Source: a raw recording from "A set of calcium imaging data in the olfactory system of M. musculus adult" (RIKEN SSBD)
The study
Two-photon GCaMP imaging in living adult mice of sensory neurons, their axon terminals in olfactory bulb glomeruli, and mitral/tufted cells, comparing activity during nasal airflow and during odors at several dilutions.

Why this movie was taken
It is one odor trial of many in the collection, not chosen for what it shows. The mouse is tracheotomized, with artificial sniffing (one cycle per 0.6 s, inferred). GCaMP3 reports calcium in mitral/tufted cells of the olfactory bulb (dendrites in glomeruli, inferred). Odor: cinnamaldehyde, 1:1000 (inferred from the file name). Stimulus times are not recorded; onset at about 55 s is inferred from signal timing in sampled trials of the series, and the end is unknown. Both panels show the same 509 x 509 µm field (1.99 µm per pixel). Left: fluorescence in gray, lightly smoothed. Right: dF/F against the 48-53 s mean: black no change, red +30%, yellow +80%, white +150% or more, blue -25%, cyan -50%. 88 frames, 0.429 s apart, 39.9 to 77.3 s of an 81 s recording. A 3-frame running mean blurs timing; motion and bleaching are uncorrected; single sniffs are not resolved, and flicker or banding may be aliasing.

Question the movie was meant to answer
Does the calcium signal change around the inferred odor time, and if so where, in which direction, when and for how long?

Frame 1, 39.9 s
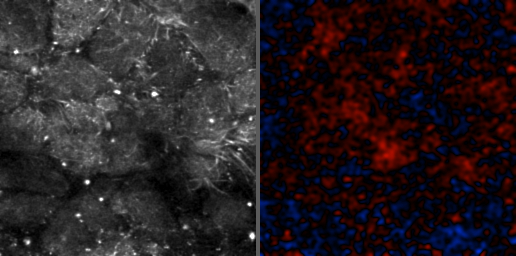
The apical dendrites of mitral and tufted cells fill the glomeruli of the olfactory bulb, each glomerulus appearing here as a rounded, finely textured territory of GCaMP3-labelled neuropil. Brighter fibres at some borders are probably dendritic shafts entering or skirting the tufts; the dark gaps are probably unlabelled periglomerular cells and blood vessels.

From other work, each glomerulus collects axons from sensory neurons expressing one odorant receptor. Those axons release glutamate onto the tufts, while local interneurons inhibit both axon terminals and dendrites. Sensory neurons also respond to the mechanical push of air, so artificial sniffing alone can drive these cells. Cinnamaldehyde should therefore act on an already active network, raising calcium in some glomeruli and perhaps suppressing it in others.

At 39.9 s, well before the inferred odor onset, the network is in its airflow-only state. A dim central glomerulus holds calcium signal about 13% above its later 48-53 s reference, and some neighbours less, while parts of the lower field sit a few percent below. Because the elevated patches are roughly glomerulus-sized, they may reflect fluctuating airflow-driven activity, though bleaching or small focus drift could contribute. No strong, glomerulus-filling response is present yet.

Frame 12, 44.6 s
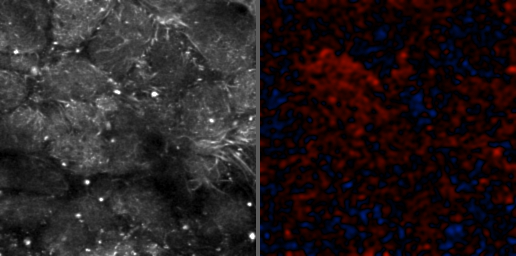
The network is still in its airflow-only state, and dendritic calcium rises and falls weakly in different glomeruli without settling into a sustained response. The central elevation seen at 39.9 s had mostly faded by 40.8 s, and weak patches then came and went elsewhere, including an upper-left glomerulus at 42.9 s. By 43.8–44.6 s the clearest excess, about 9%, fills one glomerulus above and left of centre. Its edge follows that glomerulus's border, so mitral/tufted dendrites sharing this tuft are probably active together, through common sensory input and coupling within the glomerulus.

Such rapid reversals argue against bleaching: these changes take about a second. Sniff-locked activity sampled unevenly by the scan could produce them, so their order need not mean activity spreads between glomeruli. A small area right of centre stays slightly below reference, as it was at 39.9 s; this is no new suppression. Any odor response must exceed this fluctuating background.

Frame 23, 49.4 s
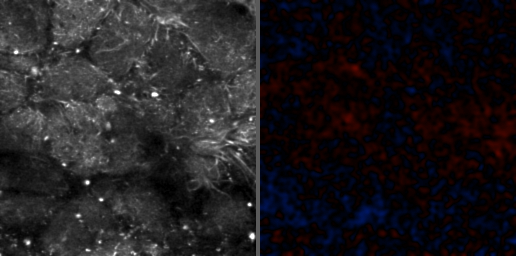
Mitral/tufted dendrites are still in the airflow-only state, with brief calcium rises that do not persist. The glomerulus above and left of centre lost its excess by 45.5 s, within about a second. GCaMP3 can report a decline that fast, so its dendrites probably had only a short burst of shared input rather than a lasting change in excitability. Part of a lower central glomerulus then rose to roughly 10% above reference at 46.8 s, had half that by 47.2 s, and lies about 4% below reference at 49.4 s; a small tuft left of centre gained about 6% at 47.6 s. Excess followed by deficit in nearly the same neuropil fits fluctuating sensory drive around a mean; inhibition need not be invoked, and uneven sampling of sniffs could look similar.

The map is calmer at 48.5–49.4 s, but these frames belong to the reference period, so small deviations are partly built in and do not show that the network has quietened. No sustained response precedes the inferred odor onset.

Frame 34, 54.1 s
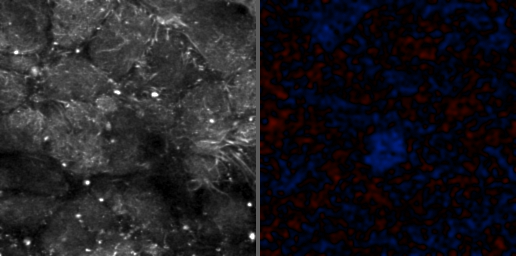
Mitral/tufted dendrites still fluctuate with no sustained rise, but by 54.1 s the dim central glomerulus has lost calcium signal across most of its tuft. It has been slipping since about 53.2 s and now lies roughly 8% below reference while its neighbours stay near theirs. Focus drift would not easily spare those neighbours, so the dendrites sharing this tuft were probably less active together, through weaker sensory input or stronger local inhibition. For calcium to fall, these cells must have been somewhat active during airflow alone. The glomerulus is dim, however, so a small loss of fluorescence gives a large percentage.

The brighter territory beside it, left of centre, fluctuates in two parts: its lower part dipped at 50.2 s and rose about 5% at 52.4 s, while its upper part dipped about 6% at 51.5 s. The two parts are therefore probably separate glomeruli, and brief tuft-wide decreases already belong to the background. The new dip is only slightly stronger, and it precedes the inferred odor onset by about a second. It could be early odor suppression or another fluctuation; only persistence can separate them.

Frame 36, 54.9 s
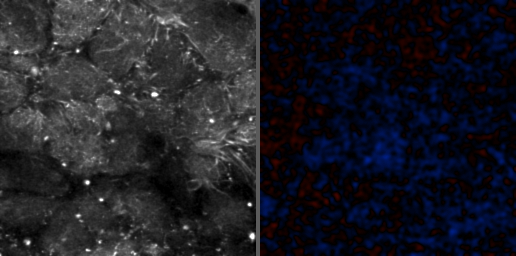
The dim central glomerulus is starting to regain calcium. Its dip was deepest, about 10% below reference, at 54.5 s; by 54.9 s most of the tuft is about 7–8% below and its border has blurred into its surroundings. The shared loss of activity in these mitral/tufted dendrites has therefore lasted nearly two seconds, perhaps two or three sniffs once the running mean is allowed for. That weakens the case for odor suppression, which should persist or deepen as odor arrives. Two repeat trials of this odor show no such dip in this glomerulus, which also favors another airflow-driven fluctuation.

Meanwhile a weaker decrease of about 2–5% spreads over the tufts to its left and much of the central and lower right field. It ignores glomerular borders and includes dim gaps between tufts, so slight focus or brightness drift is at least as likely as broad inhibition by interneurons linking glomeruli. At the inferred odor onset, no glomerulus yet shows a calcium rise above background.

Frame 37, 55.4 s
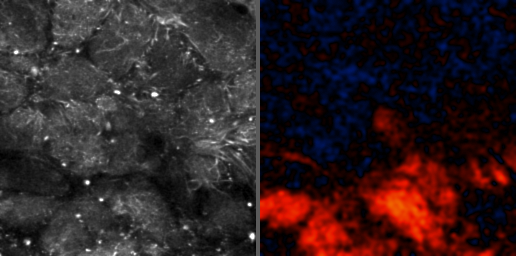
Mitral/tufted dendrites across the lower field now gain calcium together, the first change clearly larger than the airflow background. Within one frame interval, a lower central glomerulus rises to about 50% above reference and its neuropil visibly brightens, while lower-left tufts reach about 30–40%. Cinnamaldehyde has probably reached sensory neurons whose glutamate release excites these tufts, opening calcium channels and NMDA receptors. Several glomeruli join because one odor can activate many receptor types, especially at high concentration. Signal between tufts may come from crossing dendrites or out-of-focus neuropil.

Most upper glomeruli stay near or slightly below reference. This may reflect receptor selectivity, but if the scan runs downward, the lower field was simply sampled later after onset, so their silence is provisional. A small patch above the dim central glomerulus also rises, and that glomerulus's own deficit has largely gone, further weakening odor suppression as its cause. The running mean probably blunts this onset.

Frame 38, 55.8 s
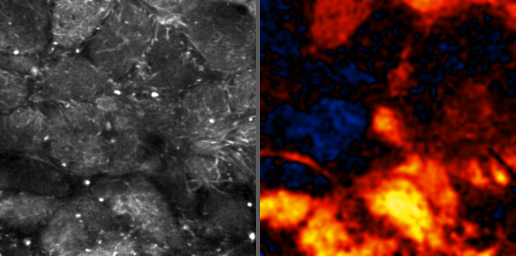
Cinnamaldehyde is now driving a strong but selective response. Mitral/tufted dendrites at the core of the lower central glomerulus roughly double their calcium signal over reference, and the lower-left tufts reach about 50–70%. The same territories deepen, which fits continued glutamate release from their own sensory axons, probably amplified by coupling among sister dendrites; GCaMP3's slow rise and the running mean also stretch the climb.

An upper-left glomerulus now gains about 20% up to its border, and another at the top edge nearly 40%. Their earlier silence therefore partly reflected timing; in a repeat trial they rise together with the lower tufts, so the order probably comes from where the scan met the sniff. Neighbours still near reference support receptor selectivity. A thin process along the upper margin of the dark left-hand territory gains about 17%, probably a dendritic shaft or axon carrying spikes past the tufts.

The territory left of centre is only about 3–6% below reference, most clearly in its upper part. Lateral inhibition through interneurons could do this, but earlier dips were as large, so it must deepen and persist to count as suppression.

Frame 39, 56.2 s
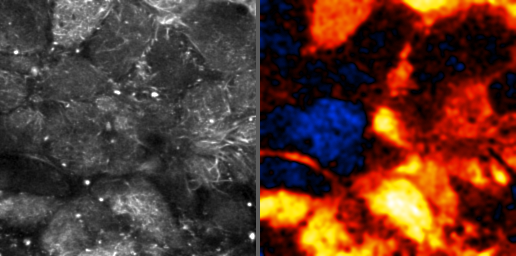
Cinnamaldehyde's effect is now diverging between glomeruli: excitation grows while one territory falls further. Mitral/tufted dendrites in the lower central glomerulus average about 105% above reference and approach 140% at their core, and the small patch above nears 100%. The top-edge glomerulus climbs fastest, to about 90%, and the upper-left one to over 40%. This climb suggests that sensory input persists, although GCaMP3 kinetics and the running mean also stretch it.

A glomerulus right of centre, barely raised at 55.8 s, now gains about 25% up to a clear border, so the response is recruiting weaker members as well as deepening. Its receptor may bind this odor less well, or its dendrites may be more inhibited; a small response also simply takes longer to clear the background.

Left of centre, the upper glomerulus drops to about 12% below reference and the lower one to about 7%, with sharper borders. Because neighbours are rising and the tissue has hardly shifted, focus drift is now unlikely. Interneurons driven by active glomeruli may be inhibiting these dendrites or their axon terminals, or the odor may reduce the receptors' airflow response. Suppression gains support, but its duration is still short.

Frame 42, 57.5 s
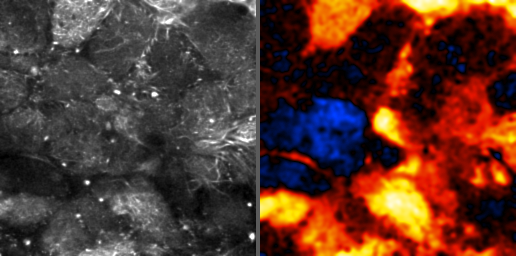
Cinnamaldehyde's response has reached a sustained but uneven phase. Mitral/tufted dendrites in the lower central glomerulus, the small patch above it and the top-edge glomerulus peak near 56.7 s and stay around 90–120%, so their sensory input is probably continuing. The lower-left tuft nearest the lower central glomerulus slips from about 65% to 40%, while its outer neighbour holds near 75%. The glomerulus right of centre also crests near 56.7 s, at about 35%, then weakens. Receptor adaptation or feedback inhibition of axon terminals, differing between glomeruli, could explain this; because loss is selective, falling odor concentration alone fits poorly.

Fibre-rich neuropil at the right edge instead climbs steadily to about 55–60%. The tissue barely shifts meanwhile and two repeat trials show the same slow climb, so this is probably a late-recruited tuft rather than movement.

Left of centre, the upper glomerulus lies about 15% below reference and the lower one about 8%. The deficit now covers both tufts, exceeds earlier dips and persists, so odor-evoked suppression becomes the better reading. Inhibition and reduced airflow-driven input remain indistinguishable.

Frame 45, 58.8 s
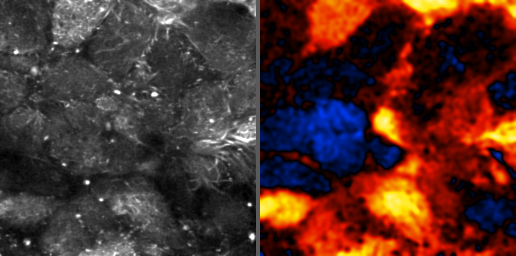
Cinnamaldehyde's excitation is easing at different rates while decreases spread. Mitral/tufted dendrites in the lower central glomerulus slip mainly before 58.4 s, from about 95% to 73% above reference, and the bright core shrinks inward; the diffuse signal beside it also dims. The small patch above declines late, to about 80%, and the outer lower-left glomerulus barely at all, so odor probably still reaches the epithelium, and adaptation or feedback inhibition specific to each glomerulus remains the better explanation.

Left of centre, the upper glomerulus stays about 13% below reference and the lower one deepens to 11%, for over two seconds, strengthening suppression. The dim central glomerulus, whose signal dipped just before the odor, falls to about 8% below, and a dim lower-right area to about 4%. Interneurons recruited by active glomeruli could spread inhibition this way, but dilating vessels absorbing more light, or slight defocus, could also darken such dim tissue.

At the right edge, fibre-rich neuropil keeps gaining, to about 80% above reference, as other responders decline. This slow build-up favors late recruitment, perhaps through input that other glomeruli only gradually release or relay.

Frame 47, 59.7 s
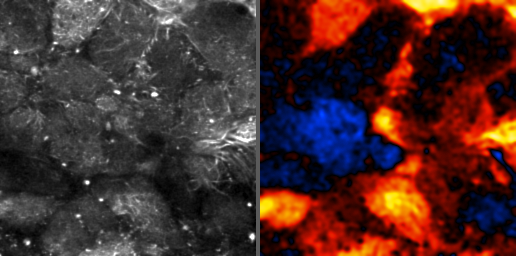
Excitation by cinnamaldehyde is now easing in all the strong lower responders, while suppression holds. Mitral/tufted dendrites in the lower central glomerulus fall from about 73% to 58% above reference, and its flanks dim too. The small patch above drops to about 60%, the outer lower-left glomerulus to 55%, and the lower-left tuft between to 20%. This shared decline makes weakening odor delivery more plausible than I allowed at 58.8 s, alongside receptor adaptation and feedback inhibition of axon terminals. However, the top-edge glomerulus holds near 100% and the upper-left one eases only slightly, so the odor has probably not simply ended.

Left of centre, the upper and lower glomeruli stay about 12–15% below reference, now for over three seconds, and the dim central glomerulus reaches about 12% below. Inhibition or lost airflow drive therefore outlasts the excitatory peak. The thin process below them, raised about 25% at 56.2 s, is back at reference. Its brief response, much shorter than those of nearby tufts, suggests a phasically active shaft or axon rather than spill-over light.

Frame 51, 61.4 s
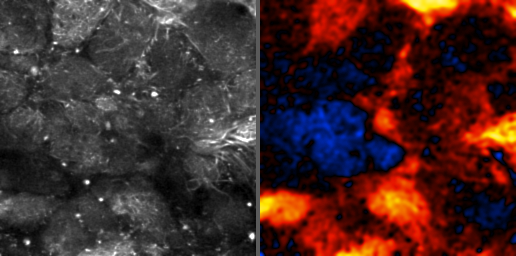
Cinnamaldehyde's excitation keeps decaying, still unevenly, while suppression outlasts it. The small patch above the dim central glomerulus falls most, from about 60% to 33% above reference, steadily over the interval, though it had held longer than the lower central glomerulus earlier. The latter eases from about 58% to 46%, and the upper-left glomerulus from 36% to 23%. The outer lower-left and top-edge glomeruli lose little, so the odor has probably not ended. Receptor adaptation or presynaptic inhibition could reduce glutamate release at different rates in each; in other work, responses reduced by 30 s of odor traced mainly to the sensory neurons rather than their terminals [PMC4585128].

Left of centre, the upper glomerulus relaxes from about 14% to 8% below reference while the lower one stays near 11%, now for over five seconds. The dim central glomerulus, with its own clear border, is about 13% below, so three adjoining tufts are suppressed to different degrees. The dark territory below returns toward reference instead, which argues against general dimming. Sustained inhibition or reduced airflow drive remains likely.

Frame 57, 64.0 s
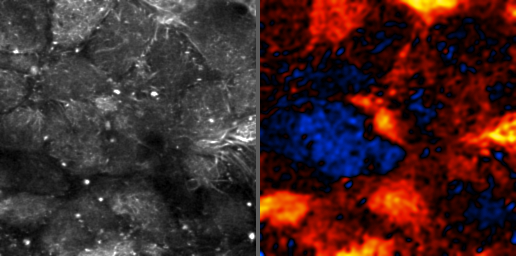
Cinnamaldehyde's excitation is no longer simply decaying: some tufts keep losing calcium while another steadies. Mitral/tufted dendrites in the lower central glomerulus slip from about 46% to 34% above reference, the top-edge glomerulus from 93% to 75%, and the outer lower-left one, after a brief upswing, from about 65% to 46%. The small patch above the dim central glomerulus instead edges up from about 33% to 43%, while the upper-left glomerulus holds near 25%. Odor is therefore probably still arriving, with adaptation or presynaptic inhibition setting a different plateau for each input.

Left of centre, the upper glomerulus eases to about 4% below reference while the lower one stays at 10–12%, now for over seven seconds. The dim central glomerulus relaxes a little around 62.7 s, then deepens again, so suppression fluctuates like the airflow activity it subtracts from.

A small bright oval of neuropil at the upper border of the suppressed territory gains about 30%, doubling its earlier rise. The tissue shifts by up to a micrometre here, but the oval also brightens late in two repeat trials, so a delayed response to the odor is more likely than movement alone.

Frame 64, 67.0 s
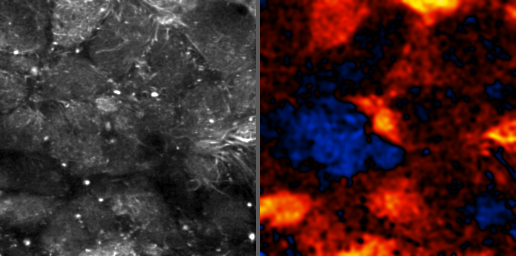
Cinnamaldehyde's response has settled into a plateau in which excited and suppressed tufts coexist. Mitral/tufted dendrites in the lower central glomerulus hold near 35% above reference through 66.6 s, then slip to 27% and contract toward their core at 67.0 s; one frame cannot show whether decay has resumed. The small patch above wavers between about 38% and 49%, so its earlier upturn was probably fluctuation rather than recovery. The outer lower-left, upper-left and top-edge glomeruli end near where they began, which fits continuing odor input balanced by adaptation and inhibition, though the odor's end remains unknown.

Left of centre, the lower glomerulus stays about 10–12% below reference, now for some eleven seconds, while the upper one wavers between zero and 7% below. A narrow, less suppressed neck separates the lower one from the dim central glomerulus, about 10% below, supporting neighbouring tufts held down together, perhaps by shared interneurons or similar loss of airflow drive. The dim lower-right area stays about 5% below, but two repeat trials show a gain there instead, so it is probably not a suppressed tuft.

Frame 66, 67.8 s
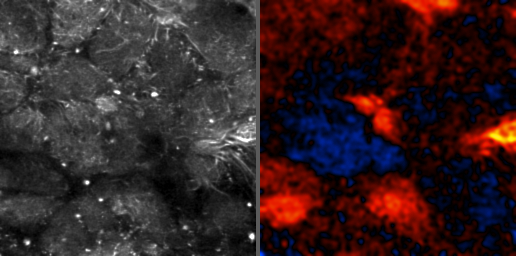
Cinnamaldehyde's plateau is breaking, as excited tufts collapse toward reference and suppression begins to ease. The glomeruli that had held longest now lose calcium within about a second: the top-edge glomerulus falls from about 74% to 37% above reference and the outer lower-left one from 44% to 30%. The upper-left glomerulus drops from 24% to 9% and loses its border, a tuft at the lower edge falls from 38% to 5%, and the small patch above the dim central glomerulus to 29%. Such shared timing fits the odor ending or weakening better than separate adaptation, with sensory axons releasing less glutamate and GCaMP3 following.

Left of centre, the upper glomerulus is back at reference and the lower one eases to about 9% below, as expected if their inhibition, or loss of airflow drive, depends on odor; the dim central glomerulus stays about 10% below. The lower central glomerulus barely declines, however, so offset remains provisional. The dim territory above the outer lower-left tuft and the right-edge fibres gain about 10%. Both gains recur at this time in two repeat trials, so they are probably offset responses, perhaps release from inhibition.

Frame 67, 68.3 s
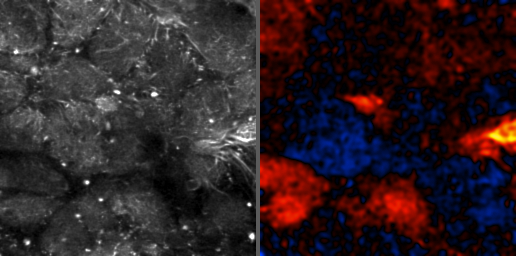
Cinnamaldehyde's excitation is now collapsing almost everywhere, which strengthens the case that odor ended or weakened sharply just before 67.8 s. Mitral/tufted dendrites in the top-edge glomerulus drop from about 37% to 11% above reference, the upper-left one to near zero, and the small patch above the dim central glomerulus from 29% to 9%. The lower central glomerulus, the earlier exception, now slips to about 20%. Falls this fast suggest that glutamate release has dropped, with GCaMP3 decay and the running mean stretching what remains. The bright oval beside the patch barely fades, so its late activity outlasts that of its neighbours.

Suppression recovers more slowly: the dim central glomerulus eases to about 5% below reference, but the lower glomerulus left of centre stays near 9%.

The dim territory above the outer lower-left tuft instead rises to about 20% within a sharp border, while the tissue hardly moves. It is probably a weakly labelled tuft excited or released from inhibition as odor leaves. The dim lower-right decrease spreads slightly at the same time.

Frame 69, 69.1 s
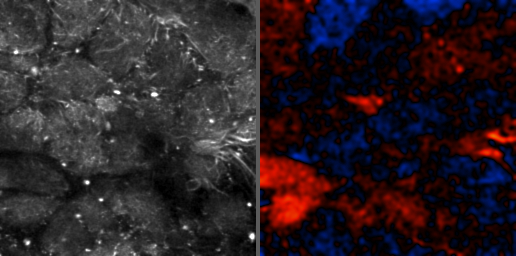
With odor drive largely withdrawn, suppressed tufts are recovering while two upper responders fall below their airflow-only level. Left of centre, the upper glomerulus returns to reference and the lower one, held down for about 12 seconds, recovers to about 4% below; the dim central glomerulus is also back. Recovery just after excitation collapses supports odor-dependent inhibition or loss of airflow drive. The lower central glomerulus halves again, to about 10%.

The top-edge glomerulus, excited at about 74% until just before 67.8 s, now lies about 13% below reference, and the upper-left glomerulus, excited at about 24%, lies 9% below within the same borders. Slow GCaMP3 decay alone cannot undershoot, so adapted sensory neurons may respond less to airflow, or interneuron inhibition may outlast the odor. Both tufts undershoot in two repeat trials, which makes a chance airflow fluctuation unlikely.

The outer lower-left tuft holds above 20% and the dim territory above it near 20%, perhaps through lingering input or, in the latter, an offset response. The right-edge fibres fall from about 60% to 19%, so their late excitation is now ending too.

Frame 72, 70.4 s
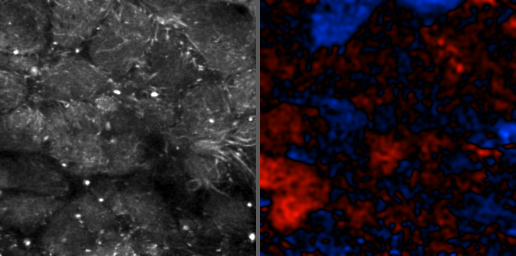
With cinnamaldehyde's drive apparently gone, most mitral/tufted tufts are returning to airflow-like fluctuation, while two upper responders stay depressed. The top-edge and upper-left glomeruli hold about 10–15% below reference with sharp borders, for over a second now. This favors an after-effect of the odor, through reduced airflow responses in sensory neurons or lingering inhibition.

Left of centre, the lower glomerulus wavers and reaches reference at 70.4 s, while the upper one slips to about 5% below, so their recoveries differ. The dim central glomerulus, suppressed until about 68 s, instead rises to about 14% above. Release from inhibition could cause such a rebound, but airflow activity alone reached this size before the odor and two repeat trials lack a comparable rise.

The lower central glomerulus is back to reference. The outer lower-left tuft eases to about 16–20% above and the dim territory above it to about 16%. The bright oval fades, and the right-edge fibres swing from about 19% above to 14% below reference. Two repeat trials show the same swing, so it is probably an after-effect like that of the upper responders.

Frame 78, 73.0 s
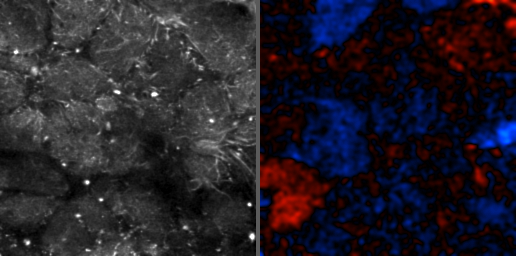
With odor drive apparently gone, the tufts left of centre do not settle at their airflow-only level. A deficit in the upper glomerulus at 70.4 s covers both glomeruli by 71.3 s, eases at 72.1 s, and is about 7–8% below reference at 73.0 s. The recovery I described at 69.1–70.4 s was therefore temporary. Lingering inhibition or weakened airflow input could hold these mitral/tufted dendrites down, but the wavering also resembles airflow fluctuation. The dim central glomerulus loses most of its rise between 70.9 and 71.3 s, too brief to favor a rebound.

The upper-left glomerulus stays about 10–13% below reference, now for nearly four seconds, strengthening a lasting after-effect of its odor response; the top-edge one eases from about 14% to 9% below. The right-edge neuropil deepens to about 20–24% below and now shows the largest undershoot.

The outer lower-left glomerulus stays about 13–18% up, after a brief peak at 70.9 s, and the dim territory above it falls to about 10%. GCaMP3 decay cannot explain almost five seconds of this; because both tufts stay raised in two repeat trials, persistent input or released inhibition is likelier than a tissue shift.

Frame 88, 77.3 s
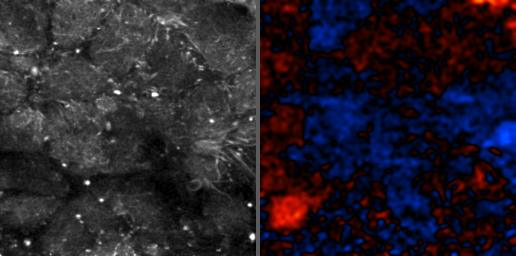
Mitral/tufted dendrites end the movie mostly in airflow-like fluctuation, with only a few tufts still displaced. Left of centre, the lower glomerulus reaches reference by 75.2 s while the upper one stays about 8% below; both are near reference at 76.4 s, then dip to about 5–9% below at 77.3 s. That last dip extends across the central and right-hand field and ignores borders, so drift or uneven sniff sampling may contribute. Lingering suppression there is now less likely than I suggested at 73.0 s.

The upper-left responder stays below reference for some eight seconds, easing from about 12% to 5% around 76 s, so a local after-effect remains plausible. The top-edge glomerulus has largely recovered, but the right-edge neuropil remains about 20% below.

The outer lower-left glomerulus falls from about 22% to 13% above reference by 76.0 s, then rebounds to 24% at 77.3 s while the dim territory above it falls to about 6%. Their divergence argues against one shared tissue shift and favors renewed sensory drive in the former, probably from airflow or residual odor.

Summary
Sensory axons carrying one receptor type converge on each glomerulus and excite the mitral/tufted dendrites there, while interneurons inhibit axon terminals and dendrites. From 39.9 to about 55 s, during airflow alone, single tufts gained or lost up to about 10–13% calcium signal for one or two seconds. At 55.4 s lower tufts rose together, and upper ones followed by 55.8 s, an order that a repeat trial does not share. The lower central glomerulus peaked near 56.7 s, at about 108% on average and 145% at its core, then declined to about 30–35% by 64–67 s; the top-edge glomerulus peaked at about 125% and held 75%. Other responders decayed at their own rates, probably through adaptation and presynaptic inhibition, while right-edge neuropil climbed slowly to about 85% by 59 s. Meanwhile two glomeruli left of centre and the dim central one fell about 8–15% below reference, either inhibited or deprived of airflow drive. Excitation collapsed between about 67.4 and 69.1 s, suggesting that the odor ended or weakened, and suppression eased around the same time or slightly later. The upper-left, top-edge and right-edge responders then undershot reference, while other tufts resumed airflow-like fluctuation, with a few still displaced at 77.3 s.

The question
Yes: calcium changes around the inferred odor time, in both directions and in particular glomeruli. Excitation appears by 55.4 s in lower tufts and by 55.8 s in upper-left and top-edge ones, and lasts about 12–13 s. Suppression left of centre begins around 55.8–56.2 s and lasts about 12–13 s in the lower glomerulus; in the upper one it is strong for about five seconds, then wavers. By 77.3 s most strong signals have gone.

The movie answers where and in which direction clearly, but when and for how long only partly. Stimulus times are unrecorded and the running mean blurs edges. Two repeat trials give nearly the same excitatory map and timing, so the response is locked to the stimulus, but without an odor-free control the odor cannot be separated from any change in airflow. The suppressed tufts repeat less well, and percentages are probably underestimates because detector offset was not subtracted.

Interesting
1. Three adjoining tufts are suppressed beside strong responders, but only the lower glomerulus left of centre is clearly suppressed in both repeat trials (about 7–11% in all three). Shared interneurons could inhibit it; in other work, stronger excitation of some mitral/tufted glomeruli went with stronger suppression of others [PMC11908152]. Odor could also reduce its receptor's airflow response. I am fairly sure of the suppression there, not its mechanism. Imaging sensory axon terminals in the same glomeruli, without airflow and with local GABA receptor block, would help separate these.

2. Three responders, upper-left, top-edge and right-edge, fall about 10–24% below reference after the odor, and do so in every trial. Adapted airflow responses or lingering inhibition could cause it. Confidence in the undershoot is high, in its cause low; terminal imaging and odor-free controls would test it.

3. The outer lower-left glomerulus remains raised by about 15–25% nearly ten seconds after the general collapse, and the dim territory above it rises only as the odor appears to end. Both recur in repeat trials, though by 77 s the lower-left rise has nearly gone in one. Residual odor, persistent network activity or released inhibition could sustain them. Measuring odor concentration with a photoionization detector, while varying pulse length and imaging terminals and dendrites together, could distinguish these.

